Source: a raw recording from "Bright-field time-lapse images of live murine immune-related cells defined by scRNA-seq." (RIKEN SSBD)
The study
The depositors filmed single live mouse cells in bright field, then isolated each with an automated cell picker and profiled it by single-cell RNA sequencing, which gave its type. One set covers three cell lines (T cell, leukemia, hematopoietic progenitor); the other covers primary peripheral blood mononuclear cells (CD4+ T, CD8+ T and B cells).

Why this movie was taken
It is one recording of many in the blood-cell set, collected to pair label-free images with a sequencing-based identity; it was not chosen for any event. It shows one primary cell, typed afterwards as a B cell. No treatment, stimulus or control is recorded; medium, temperature and substrate are unknown. Imaging was greyscale transmitted light on a Nikon Ti2-E inverted microscope, 20x objective, one focal plane. Brightness is optical contrast and depends on focus; there is no reporter. There are 30 frames, 1 min apart, 0 to 29 min. The 32 x 32 µm crop, enlarged 4x to 0.08 µm per pixel, appears to be re-centred on the cell in each frame (inferred), so travel across the dish cannot be read. Contrast is fixed; no frames were dropped or averaged.

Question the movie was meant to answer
What do the outline, size, internal texture and optical contrast of this cell look like over 29 min, and do any of them change?

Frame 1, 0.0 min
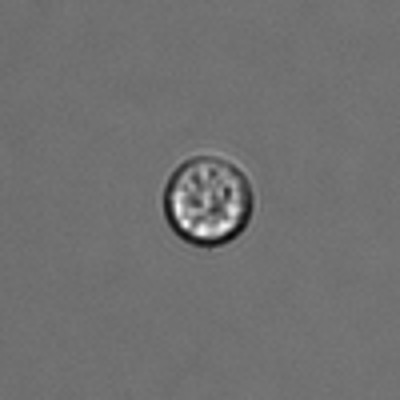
A single mouse B lymphocyte from peripheral blood rests here as a nearly round cell about 7 µm across, the size expected of a small, unactivated lymphocyte. In such cells a nucleus packed with condensed chromatin typically fills most of the volume, leaving a thin cytoplasmic shell with a few mitochondria and little secretory membrane. Beneath the plasma membrane, an actin cortex under myosin tension, with ezrin-type linkers and short microvilli, holds a suspended cell round. Chemokine or antigen-receptor signals can break that symmetry, driving polarisation, ruffling or spreading.

No stimulus is recorded, so the film asks whether an undisturbed B cell keeps its outline, size, texture and refractility for half an hour.

At the start the cell is unpolarised: its rim is smooth and continuous, with no lamellipodium, uropod or bleb, which suggests a cortex under even tension and little adhesion. A tiny point on the rim could be a microvillus or attached debris. The sharp refractive edge argues for an intact membrane and a dense interior. The mottled texture probably combines chromatin clumps with overlying organelles, but no nuclear boundary can be resolved. The stronger contrast along one side may reflect oblique illumination or focus, so I would not read it as polarity.

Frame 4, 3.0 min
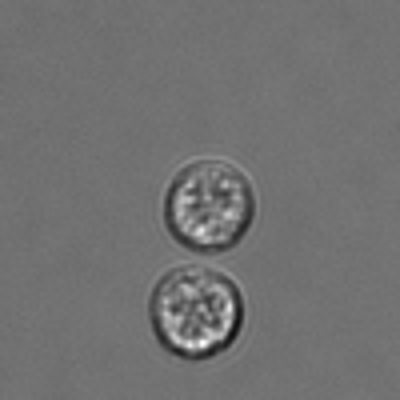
The unpolarised B cell is travelling, and its drift has brought it alongside a second round cell of similar size. Against the fixed grain of the background it covers about 13, 10 and then 9 µm in successive minutes on a nearly straight heading. The other cell enters view at 2 min and hardly shifts against that grain, so the B cell closes most of the roughly 8 µm, leaving a gap of about 1 µm between the rims. Naive mouse B cells crawl at about 8 µm/min in lymph node follicles (PMC9627044), so speed alone does not exclude crawling. Crawling lymphocytes usually show a leading edge and a uropod, however, and the B cell shows neither, so being carried by flow or rolling along a slope is more likely. The neighbour's type is unknown, and no adhesion is visible; microvilli bridging the gap would be too fine to see.

The B cell keeps its diameter near 7 µm, so its cortex still appears to hold an even shape. Its internal mottling rearranges every minute, as a rolling cell's would, although organelle movement could add to it. Its rim contrast weakens at 3 min while the neighbour's stays stronger, perhaps from a small change in height relative to focus; with size steady, I see no evidence of swelling or membrane damage.

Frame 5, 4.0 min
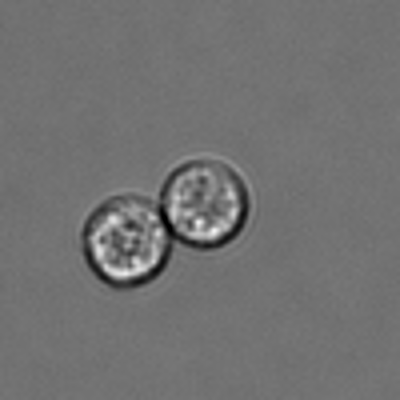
The B cell now touches its neighbour and begins to pass around it. Against the background grain the B cell moves about 7 µm in this minute and veers about 30° from its previous course, while the neighbour shifts only about 0.5 µm. The roughly 57° change in the line between the cells therefore comes mainly from the B cell being deflected by a nearly fixed obstacle. It still forms no leading edge or uropod, so passive drift or rolling remains likelier than crawling.

The touching rims share a dark band about 2-3 µm long. Two refractive edges overlapping in projection would darken this way, so the band alone does not show a flattened, adherent junction. In other lymphocytes, integrins such as LFA-1 binding ICAM-1 can hold brief contacts, and an immune synapse would broaden and flatten the interface; here both cells stay nearly round beyond the contact, as stiff cortices would keep them.

The B cell's diameter is still near 7 µm. Its rim contrast has recovered, supporting a focus change at 3 min over membrane damage, while its internal mottling has rearranged again, consistent with turning.

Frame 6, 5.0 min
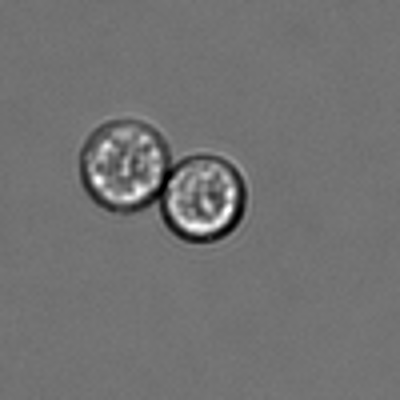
The B cell stays in contact as it works its way around its neighbour, moving about 5.6 µm against the background grain while the neighbour shifts only about 0.5 µm. The line between the cells turns by nearly 50° and their centres remain about 6.6 µm apart, so the pair is not revolving as a doublet: the B cell is sliding or rolling along a nearly stationary one. It is slower than before the encounter, as an obstacle, friction or weak adhesion through microvilli or integrins could make it. The dark contact band has not clearly lengthened and both outlines stay round, so there is no sign of synapse-like flattening.

The B cell's internal mottling does not simply rotate in the plane, which would fit rolling, although organelles may also shift. The heavier rim stays on the same side of the B cell as it passes, supporting an optical cause over cell polarity. The B cell remains about 7 µm wide; its stronger rim and the neighbour's weaker one probably reflect different heights relative to focus.

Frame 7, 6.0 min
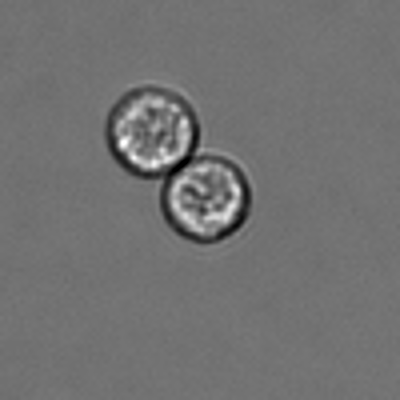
The B cell is held back at its neighbour, moving only about 3 µm in this minute against 9-13 µm per minute before they met. It also turns inward around the neighbour's far side instead of continuing on its earlier course, while the neighbour again shifts less than 0.5 µm. With the obstacle already passed, simple drift would be expected to carry the B cell away, so staying in contact favours a weak, brief attachment through microvilli or integrins; slower fluid behind the neighbour could also shelter it. The line between the cells turns about 28° and their centres are 6.8 µm apart. The contact band turns with it and stays 2-2.5 µm long, so the contact point has shifted without growing into a broad junction.

A bright spot near the neighbour's edge keeps almost the same orientation while the contact point moves. If it is one organelle or granule, the neighbour is hardly turning, which fits its nearly fixed position, but the uneven lighting of both cells could also favour that side.

The B cell's internal pattern is replaced again and its rim is fainter and more even than a minute ago, probably through out-of-plane turning and a changed focal height. Its apparent width, 7.0-7.3 µm, does not clearly show swelling. A faint unevenness on the rim away from the neighbour is too small to call a bleb or ruffle.

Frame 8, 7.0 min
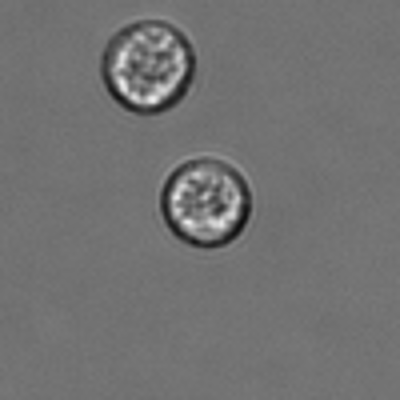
The B cell comes free of its neighbour within this minute, ending a contact seen at 4, 5 and 6 min that lasted less than four minutes. It moves about 6.5 µm against the background grain, back near its earlier heading, while the neighbour shifts less than 1 µm. Their centres move from about 6.8 to 11.9 µm apart, leaving a gap near 4.5 µm. Full release with no visible bridge argues against a stable adhesive junction. A weak hold that gave way under the drift would fit both the slowing and the release, although a thin membrane tether would be too fine to see.

The B cell's formerly touching rim is smooth and rounded, with no persistent dent or pulled-out membrane, as an elastic cortex would leave it. The dark band vanishes with the contact, supporting overlapping refractive edges as its main cause. The neighbour's near side looks slightly tapered, but one frame cannot distinguish shape change from tilt or focus.

The B cell forms no clear leading edge or uropod, so drift or flow probably separated the pair. It stays about 7.2 µm wide, while its mottling rearranges again, consistent with turning.

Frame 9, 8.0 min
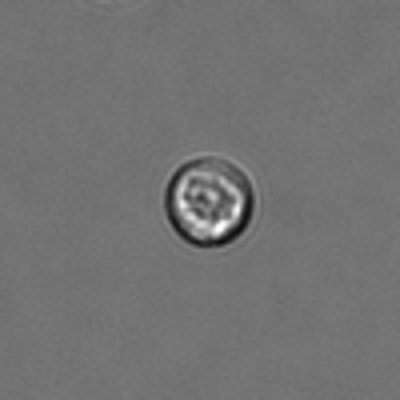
The B cell is alone again, having drifted on without re-contacting its neighbour. It covers about 10 µm against the background grain in this minute, so it is back at its pre-contact speed and course. A faint arc at the edge of view lies where a stationary neighbour's halo should be, which puts the centres about 22 µm apart, roughly 10 µm more than a minute ago. Immediate recovery of speed with no visible tether means any attachment was short-lived. The neighbour's shape can no longer be checked.

The B cell's mottling now sits slightly off-centre inside a bright ring, leaving a smoother crescent about 1 µm wide along one flank. This may be an eccentric nucleus with thicker cytoplasm beside it, turned into profile, but focus or tilt could produce the same pattern and no nuclear envelope is resolved. The outline over the crescent stays smooth, arguing against a bleb or lamellipodium. At 7.0-7.3 µm wide, the cell shows no clear swelling, spreading or lasting response to the encounter.

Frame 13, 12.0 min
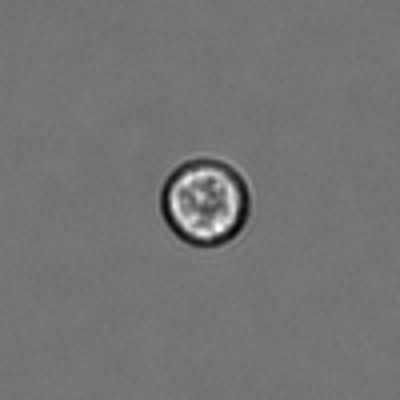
The B cell keeps drifting alone, round and unpolarised, covering about 41 µm in four minutes against the background grain, 8-11 µm in each and on much the same heading. Travel this steady without a lamellipodium or uropod fits a resting cell being carried or rolling, with an evenly tensed cortex, better than crawling. It is still 7.1-7.2 µm wide and forms no lasting bleb, so neither the brief contact nor its ending has triggered visible spreading or polarisation.

The smooth crescent at 8 min is gone a minute later and does not return. Loss that quick, without a change in outline, fits an eccentric nucleus turning out of profile, or a focus shift, better than a lasting reorganisation of the cytoplasm.

The mottling is redrawn every minute. A cell this size rolling without slip at 10 µm/min would turn about 160° each minute, enough to replace the view, and contact with a neighbour is not needed; organelle movement may add to it. A bright spot lies near the centre at 9 min and others lie closer to the edge at 11 and 12 min, but they cannot be followed as one organelle. The rim is darker and more even than at 8 min, though still heavier on one side, so focal height or the cell's changing place in the illuminated field probably contributes, alongside any oblique illumination.

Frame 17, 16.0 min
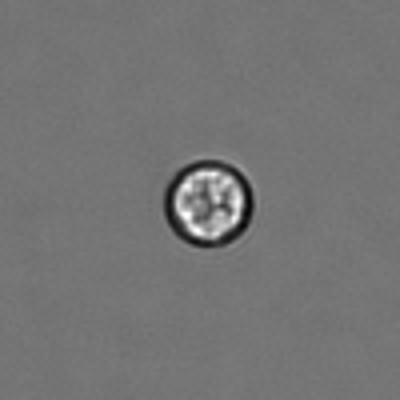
The B cell's drift stops and then restarts. It moves about 13 µm against the background grain by 13 min, only about 1 µm in each of the next two minutes, and nearly 7 µm by 16 min. A brief catch on the surface through microvilli or integrins could hold it, but a local obstacle or a lull in flow would look the same. It stays round and unpolarised through stop and release, with no lamellipodium, uropod or bleb, so there is no sign of adhesion-driven spreading. Its diameter holds at 7.1-7.3 µm. At 15 min it is about 4% longer than wide, but by 16 min it is round again; tilt of a slightly non-spherical cell or a focus shift could explain this.

From 13 to 14 min, as the cell stalls, a central bright spot and some of the pattern around it are kept, which suggests that less turning preserves the view. The spot may be one organelle or a gap between chromatin clumps, but a round cell also acts as a lens and can brighten its own centre. By 15 min the pattern is redrawn although the cell has barely travelled, so turning in place, organelle movement or focus must also change it.

A rounded patch about 2 µm across appears near the edge at 15 min. A vesicle or chromatin clump could look like this, but by 16 min it can no longer be identified, so neither vacuole formation nor nuclear reshaping is established. The strong rim contrast still favours an intact, dense cell.

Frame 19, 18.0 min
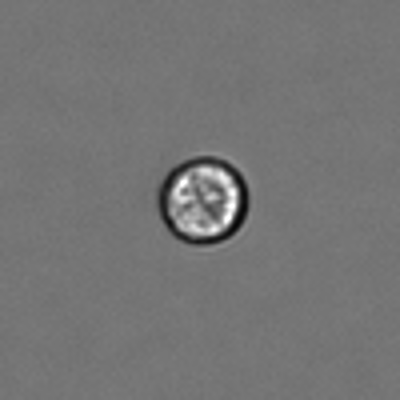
The B cell is drifting again at its earlier pace, about 9-10 µm per minute, still round, dense and unpolarised, and its interior probably keeps turning in and out of profile. At 17 min a smooth crescent a little under 1 µm wide reappears along one flank, beside an oval bright ring that encloses the mottling, and by 18 min it has gone again. This resembles the crescent at 8 min, so its recurrence modestly strengthens the idea of an off-centre, slightly oval nucleus with a thicker pocket of cytoplasm beside it. A repeated focus effect is still possible, and no nuclear envelope is resolved.

At 18 min a dark, fairly straight band about 4 µm long crosses the interior. A nuclear cleft or aligned chromatin clumps seen edge-on could produce it, but a single frame cannot show a lasting structure.

The outline is about 3% longer than wide at both 17 and 18 min, but the long axis lies some 60° away from where it was a minute earlier. A slightly non-spherical cell turning as it travels would do this, although a difference this small is near the limit of measurement. Diameter remains about 7.1-7.2 µm, with no bleb or lamellipodium, so the membrane and cortex appear unchanged.

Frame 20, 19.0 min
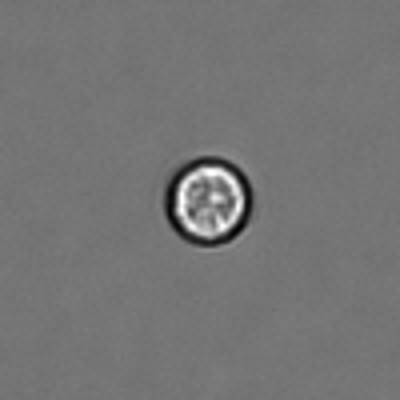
The B cell drifts on, still round and unpolarised, but its interior changes from a mottled disc crossed by a dark band to a mottled core about 4-4.5 µm across inside a continuous bright ring. The straight band from 18 min is gone, so it was probably a passing view of chromatin or organelles rather than a lasting cleft. The core could include the nucleus seen nearly face-on, but the dark rim has also thickened all round, so a change in focal height may account for much of the ring. I would not take its inner edge as the nuclear envelope.

A bright spot stays about 1 µm from the centre, displaced to the same side as a minute ago, although the cell has travelled about 9 µm. If it is one organelle or chromatin gap, the cell slid rather than rolled this minute, since rolling without slip would have turned it through well over 90°; a different feature may simply have come into the same place.

The outline is about 3-5% longer than wide, roughly 7.2 by 7.0 µm, close to earlier fluctuations. With no bleb or protrusion, there is no sign of swelling or activation.

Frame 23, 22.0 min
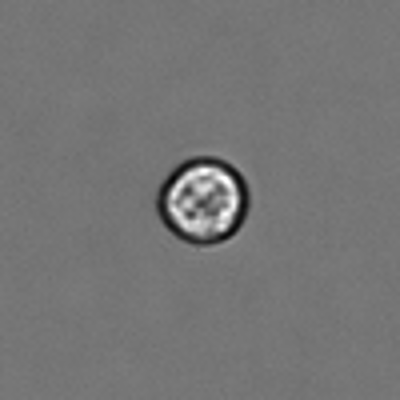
The B cell remains compact, but by 22 min its outline is slightly angular: one flank forms a low, blunt corner between two flatter stretches of rim, after a nearly round outline at 20 min and a faint flattening beside it at 21 min. A local change in cortical tension or a small membrane bulge could do this, but so could a non-spherical cell turning into profile. The bulge is only a few tenths of a micrometre high, the rim over it stays continuous, and the cell is still about 7.2-7.4 µm wide, so I would not call it a bleb or the start of polarisation unless it grows or persists.

The thick rim and bright ring persist throughout, suggesting fairly steady focus, yet the mottling is still redrawn every minute, ending as separate dark clumps between bright patches. That favours turning or organelle movement over focus alone. The bright spot from 19 min cannot be followed reliably, and no individual clump can be identified as chromatin or an organelle.

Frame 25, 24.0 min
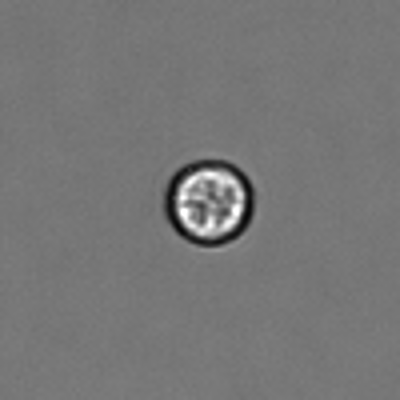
The B cell loses the blunt corner seen at 22 min within a minute and is round again by 24 min, so the corner was not the start of polarisation. In between, at 23 min, the cell is oval, roughly 7.3 by 6.9 µm, with a slightly uneven rim on the side away from the former corner; by 24 min it measures about 7.1 µm both ways. A slightly irregular cell turning through different profiles would do this, as would a small cortical deformation that relaxes. In other cells small blebs can retract in about a minute, so one-minute sampling cannot separate these.

A minute point on the rim at 23 min, like that at the start, could be a microvillus tuft or debris; it is not evident at 24 min.

The interior goes from fine mottling to several dark clumps separated by bright gaps. Lymphocyte heterochromatin is clumped this way, but overlying organelles could look similar. The rim stays thick and dark, favouring turning over a large focus change and an intact cell.

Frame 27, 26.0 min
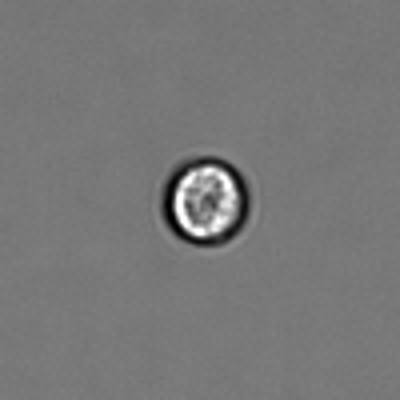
The B cell stays compact and unpolarised, but by 26 min it shows a slightly oval profile, about 7.3 by 6.9 µm, after remaining almost round at 25 min. This repeats the oval seen at 23 min, so turning of a slightly non-spherical cell still explains it better than a progressive shape change.

The interior also becomes oval. Dark clumps around a small bright centre at 25 min give way to an elongated mottled core, roughly 3.5 by 4.7 µm, with a brighter, smoother region beside one flank. An off-centre nucleus seen in profile could look like this, as suggested at 8 and 17 min. The wider halo around the cell points to some focus change too, however, and no nuclear envelope is resolved.

A faint blurred thickening outside one part of the rim at 26 min could be a low membrane bulge out of focus, or an optical effect. The rim inside it is continuous, so neither a bleb nor membrane damage is established.

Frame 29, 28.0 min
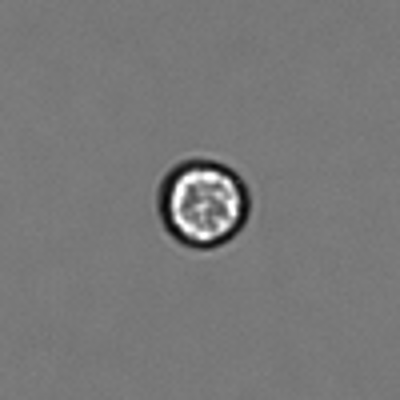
The B cell goes from an oval profile back to a nearly round one and is still compact and unpolarised, so the oval at 26 min was again transient. It measures about 7.2 by 7.0 µm at 27 min and 7.3 by 7.2 µm at 28 min, within its earlier range, which argues against progressive swelling or spreading.

The interior rounds up too. The elongated core and the smoother region beside it are gone by 27 min, leaving a mottled disc about 4 µm across, and by 28 min dark clumps surround a bright centre. An off-centre, oval nucleus turning from profile toward face-on would explain both changes, although organelle movement could add to the new pattern and no nuclear envelope is resolved.

The blurred thickening outside the rim is faint at 27 min and recurs on roughly the same side at 28 min while the interior is redrawn, which favours an optical effect over a bleb. A minute point on the rim at 28 min could again be a microvillus tuft or debris; the rim remains continuous there.

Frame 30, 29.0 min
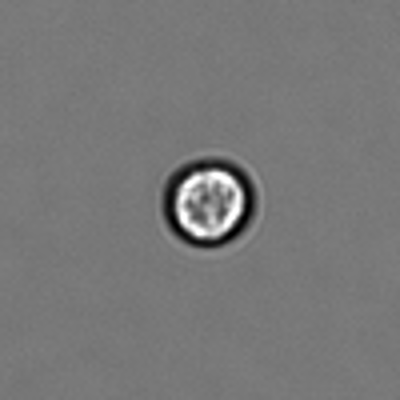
The B cell ends the recording compact and unpolarised, with no activation-like spreading, sustained blebbing or visible loss of membrane integrity over 29 min, despite having travelled about 240 µm. It measures about 7.3 by 7.0 µm. One flank flattens slightly in this last minute, much like the transient flattening near 21-22 min, so a slightly irregular cell turning into profile or a small cortical deformation remains possible.

The bright centre at 28 min gives way to dark clumps separated by a paler, roughly radial gap. Clumped heterochromatin with overlying organelles could look like this, but a nuclear cleft cannot be established. The halo is now more continuous and the rim point is gone, so focus probably contributes too.

Across the film, size and overall shape hold while the dark rim and the bright ring inside it strengthen gradually. The background brightens over the same time, so the cell's changing place in the illuminated and focused field explains this better than rising cell density. The nearly straight path, 240 of 247 µm, and the lack of a front or uropod point to passive drift with some rolling, which would help redraw the interior each minute. The brief contact slowed this drift but left no visible lasting response, though signalling without a shape change would be invisible here.

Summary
A small, unactivated B lymphocyte stays round because actomyosin cortical tension, with linkers to the membrane, resists deformation. Its nucleus, packed with condensed chromatin, typically fills most of the volume. Receptor or adhesion signals can break this symmetry; none was recorded as applied here.

The cell is smooth, unpolarised and about 7 µm wide, yet it travels. Against the fixed grain of the background it moves typically 9 µm per minute along a nearly straight path of about 240 µm. Naive B cells can crawl that fast in tissue, about 8 µm/min (PMC9627044), but this one forms no leading edge or uropod. Two other B cells from the same plate drift on a similar heading, so flow or a slope is the likelier cause.

A second round cell enters view at 2 min and stays nearly fixed while the B cell reaches it, touches it at 4, 5 and 6 min and passes around it. The B cell slows to 3 µm per minute, comes free by 7 min and regains its pace by 8 min, with no visible flattening of either cell. It stalls again, alone, between 13 and 15 min.

A smooth crescent appears at 8 and 17 min, clearer ovals at 15, 23 and 26 min, and a blunt corner at 22 min; all are transient. The mottling changes every minute, probably through rolling, organelle movement and focus. No sustained bleb, spreading or polarisation appears by 29 min.

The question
The movie answers this partly. Outline and size are answered clearly: the cell is nearly round, 7.0-7.4 µm across apart from brief ovals with a short axis of 6.8-6.9 µm, and shows no progressive change. The most obvious outline departure, at 22 min, is a few tenths of a micrometre and gone at 23 min. Texture is mottled and changes every minute, but structures cannot be identified or followed reliably. Optical contrast does change, and progressively: after its faintest point at 3 min the rim grows darker and more even, and by 29 min it is about half as deep again as at the start, with a much brighter inner ring. The background brightens in parallel. Another B cell from this plate that travels as far shows the same rise, while one that stops early shows neither, though its rim was already strong at the start. Place in the field, height or focus is therefore the likelier cause, but one focal plane cannot exclude altered cell density.

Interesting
First, the B cell slows and curls around the neighbour's far side at 6 min instead of drifting straight on, then stalls away from any visible cell at 13-15 min. Weak, brief attachment through microvilli or integrins could explain both, as could sheltered flow or an uneven surface. The slowing and the stall are clear; adhesion is uncertain. Faster imaging with LFA-1 blockade, beside beads reporting flow, would test it.

Second, a smooth flank beside an off-centre core at 8 and 17 min, and less clearly at 26 min, could be an eccentric nucleus with a thicker cytoplasmic pocket, perhaps holding the centrosome and Golgi. Confidence is low to moderate. The pattern is partly kept as the cell stalls from 13 to 14 min but also from 18 to 19 min while it travels, and it changes during the stall, so rolling alone does not explain the redrawing. Live DNA, Golgi and centrosome labels with z-stacks would test both ideas.

Third, the blunt corner at 22 min and later ovals could be small cortical relaxations or an irregular cell turning. The shapes are visible; their cause is uncertain. Imaging membrane and F-actin in three dimensions every second, with and without a myosin inhibitor such as para-nitroblebbistatin, could distinguish them.

